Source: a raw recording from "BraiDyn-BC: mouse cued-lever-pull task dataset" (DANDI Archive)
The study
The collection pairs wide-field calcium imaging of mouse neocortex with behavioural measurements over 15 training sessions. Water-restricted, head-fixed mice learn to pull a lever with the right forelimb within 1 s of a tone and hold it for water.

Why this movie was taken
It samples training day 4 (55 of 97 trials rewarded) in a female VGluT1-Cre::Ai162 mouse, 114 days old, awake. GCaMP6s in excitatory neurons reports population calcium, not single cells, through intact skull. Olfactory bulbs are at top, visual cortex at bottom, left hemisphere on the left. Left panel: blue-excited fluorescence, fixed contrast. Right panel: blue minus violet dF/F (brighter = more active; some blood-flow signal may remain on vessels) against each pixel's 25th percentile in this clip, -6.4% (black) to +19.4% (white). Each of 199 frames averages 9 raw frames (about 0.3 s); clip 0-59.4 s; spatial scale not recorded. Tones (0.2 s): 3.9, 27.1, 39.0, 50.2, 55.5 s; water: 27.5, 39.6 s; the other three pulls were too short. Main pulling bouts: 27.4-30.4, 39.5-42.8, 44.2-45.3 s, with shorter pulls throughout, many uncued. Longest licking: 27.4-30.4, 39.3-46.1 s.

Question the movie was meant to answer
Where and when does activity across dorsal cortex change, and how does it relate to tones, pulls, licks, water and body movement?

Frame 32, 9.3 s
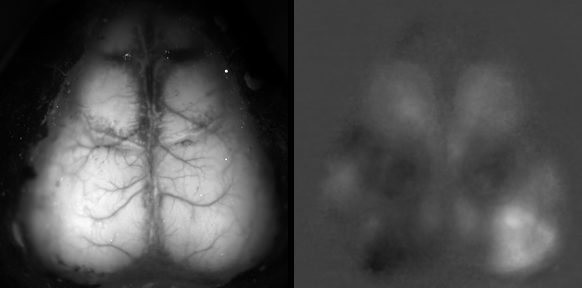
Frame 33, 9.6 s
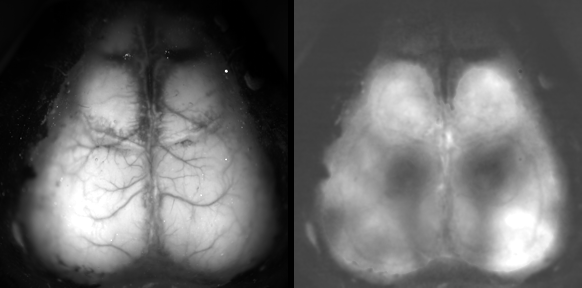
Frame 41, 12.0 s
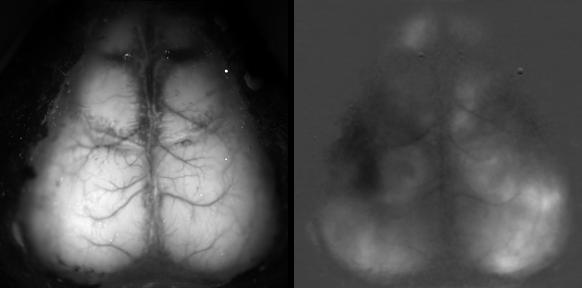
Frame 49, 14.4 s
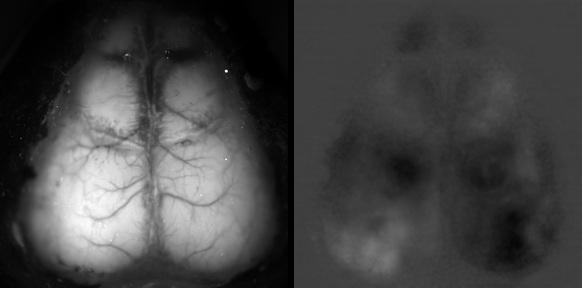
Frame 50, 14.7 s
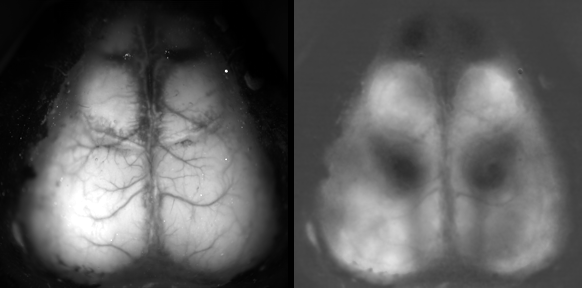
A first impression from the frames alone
The two visual cortices repeatedly uncouple and swap dominance while limb cortex stays matched. Seen: right dominant at 9.3 s, left at 14.4 s, right at 20.1 s, left trough at 21.3 s and left peak at 21.9 s, right at 45.6-47.4 s, left at 59.4 s, yet matched at 36.0 s. The notes give a left-right correlation of 0.56, against 0.96 for the limb patches and about 0.8 for visual cortex in two other sessions. Known: visual pathways mostly cross, so lateralised input or eye movement can produce asymmetry. Inference: rapid alternation with no described visual stimulus may instead reflect independent local activity in each hemisphere.

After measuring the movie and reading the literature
Left and right visual cortex are loosely matched
In one minute from a mouse working in the dark, the left and right visual cortices shared much of their activity but each also had strong bursts of its own, while the limb areas of the two hemispheres rose and fell almost together; published imaging already shows that part of visual cortex is less matched across the brain than most areas.

No cause could be tested: eye position, pupil, light leakage and functional V1 borders were not supplied. What follows is a description.

In this minute the two visual cortices at times go their own way while the limb areas do not. Right V1 is bright alone from about 8.4 to 9.3 s, left V1 dominates at 14.4, 19.2, 21.9 and 59.4 s, and both rise together at 36 s. All the moments listed by the first reader have the stated sign, 20.1 s only weakly. Left-right correlation is 0.68 in V1 and 0.97 in limb cortex, a gap of 0.30 (interval 0.17-0.42) that remains at equal distance from the midline.

The processing did not make it. Blue fluorescence alone gives the same trace, and motion and noise are negligible. Dropping clipped frames or averaging further lowers V1 matching, not limb matching. The excerpt does matter: V1 matching is 0.65 in the first half and 0.80 in the second.

The strong wording needs trimming. After removing other areas' activity the two sides stay positively correlated (0.38), and only 9 of 108 large steps are clearly opposite. Shared activity plus a private part on each side is enough; 'uncoupling' and rivalry are not shown.

How general is it? V1 is numerically below limb in 6 of 6 clips from four mice, but clearly so in only 3 of 6. Both other sessions of this mouse are borderline, and in one of them frame-to-frame changes show no gap. Barrel cortex is level with or below V1 in 2 of 6. The main clip's V1 matching is lower than in 4 of 5 others. More consistent is the shape: matching dips partway across V1 and recovers laterally in 6 of 6, clearly in 5 of 6. That fits monocular V1, an inference from position.

The nearest known result is PMC6510533: in awake mice ongoing activity is mostly bilateral, but less than expected in monocular V1. The dataset paper does not report it in the passages read. What is left is an example in darkness during a lever task.

The reader's 'independent local activity' is partly supported: the private components are seen, their local origin is untested. Non-visual saccade signals are a serious alternative (PMC9534749), though published head-fixed rates near 3 per minute look low for 8 switches. Licking and pulling do not change asymmetry size detectably here, but relate to it in two other sessions, and left-right correlation was lower around them in this clip. This is an ordinary property seen in a strong example.

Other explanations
1. Eye movements, including non-visual saccade signals. About 35% for a substantial part (can act together with the best explanation); not testable here. For: direction-selective saccade responses in V1 persist after TTX in both eyes (PMC9534749); head-fixed saccades are conjugate (PMC10506534). Against: about 3 per minute there, fewer than the 8 switches here.

2. One-sided light or visual input. About 15%; not testable. Darkness and eye shielding are stated, but 850/910 nm LEDs were on and leakage was not measured. Constant light alone does not give alternation.

3. Uneven blood-flow correction, motion, ROI misplacement, clipping or averaging. Below 5%. Blood flow is judged from blue-only agreement, since the violet channel was not supplied.

4. Reciprocal competition between hemispheres. Below 5%: residual r positive, 9 of 108 large steps opposite.

5. Licking or pulling. Not detected in main for |R-L| (p=0.77, p=0.60), though left-right r was lower around them (licks 0.53 against 0.70; pulls 0.52 against 0.76; untested). On day 13 |R-L| was smaller around licks and pulls (p<0.01); in rec_16130903 the sign shifted (p 0.01 or less) (several tests, uncorrected). Contribution remains possible.

6. Epileptiform events. Unlikely: the authors report no aberrant short, large events; I did not test it.

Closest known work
PMC6510533 (opened; eLife 2019), the nearest: wide-field voltage and calcium imaging in awake mice. Ongoing activity largely bilateral, strong in S1 and near the midline, lower than expected in monocular V1, not significantly different between task and passive. Same: weak left-right V1 matching against strong somatosensory matching, with recovery not explained by distance alone. Different: visual detection task, pre-stimulus periods without eye movements, mapped V1. Left as new: only an example in darkness during a lever task, with individual alternating events in one clip.

PMC9534749 (opened): non-visual, direction-selective saccade responses in V1; single units in one hemisphere.

PMC10506534 (opened): saccade-responsive neurons in mouse visual cortex; no left-right comparison in the passages read.

PMC8253780 (opened): left-right barrel correlation falls during whisking; same kind of effect, another area.

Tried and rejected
- Left-right competition.
- Time lag: best lag 0 s in 6 of 6 clips, at 0.3 s resolution.
- ROI misplacement: best contralateral patch 0.73 against 0.70.
- Distance from midline as the reason limb is better matched: gap unchanged in main.
- Motion, noise, clipping, averaging.
- |R-L| with body load, frontal or limb activity: r -0.19 to 0.21.
- Lick and pull alignment: none for |R-L| in main, mixed elsewhere.
- Retrosplenial co-lateralisation (r 0.46-0.78): slope rises smoothly from the midline to V1, so spread light is enough.
- Main limb R-L also follows V1 R-L weakly (0.41, null 0.32).

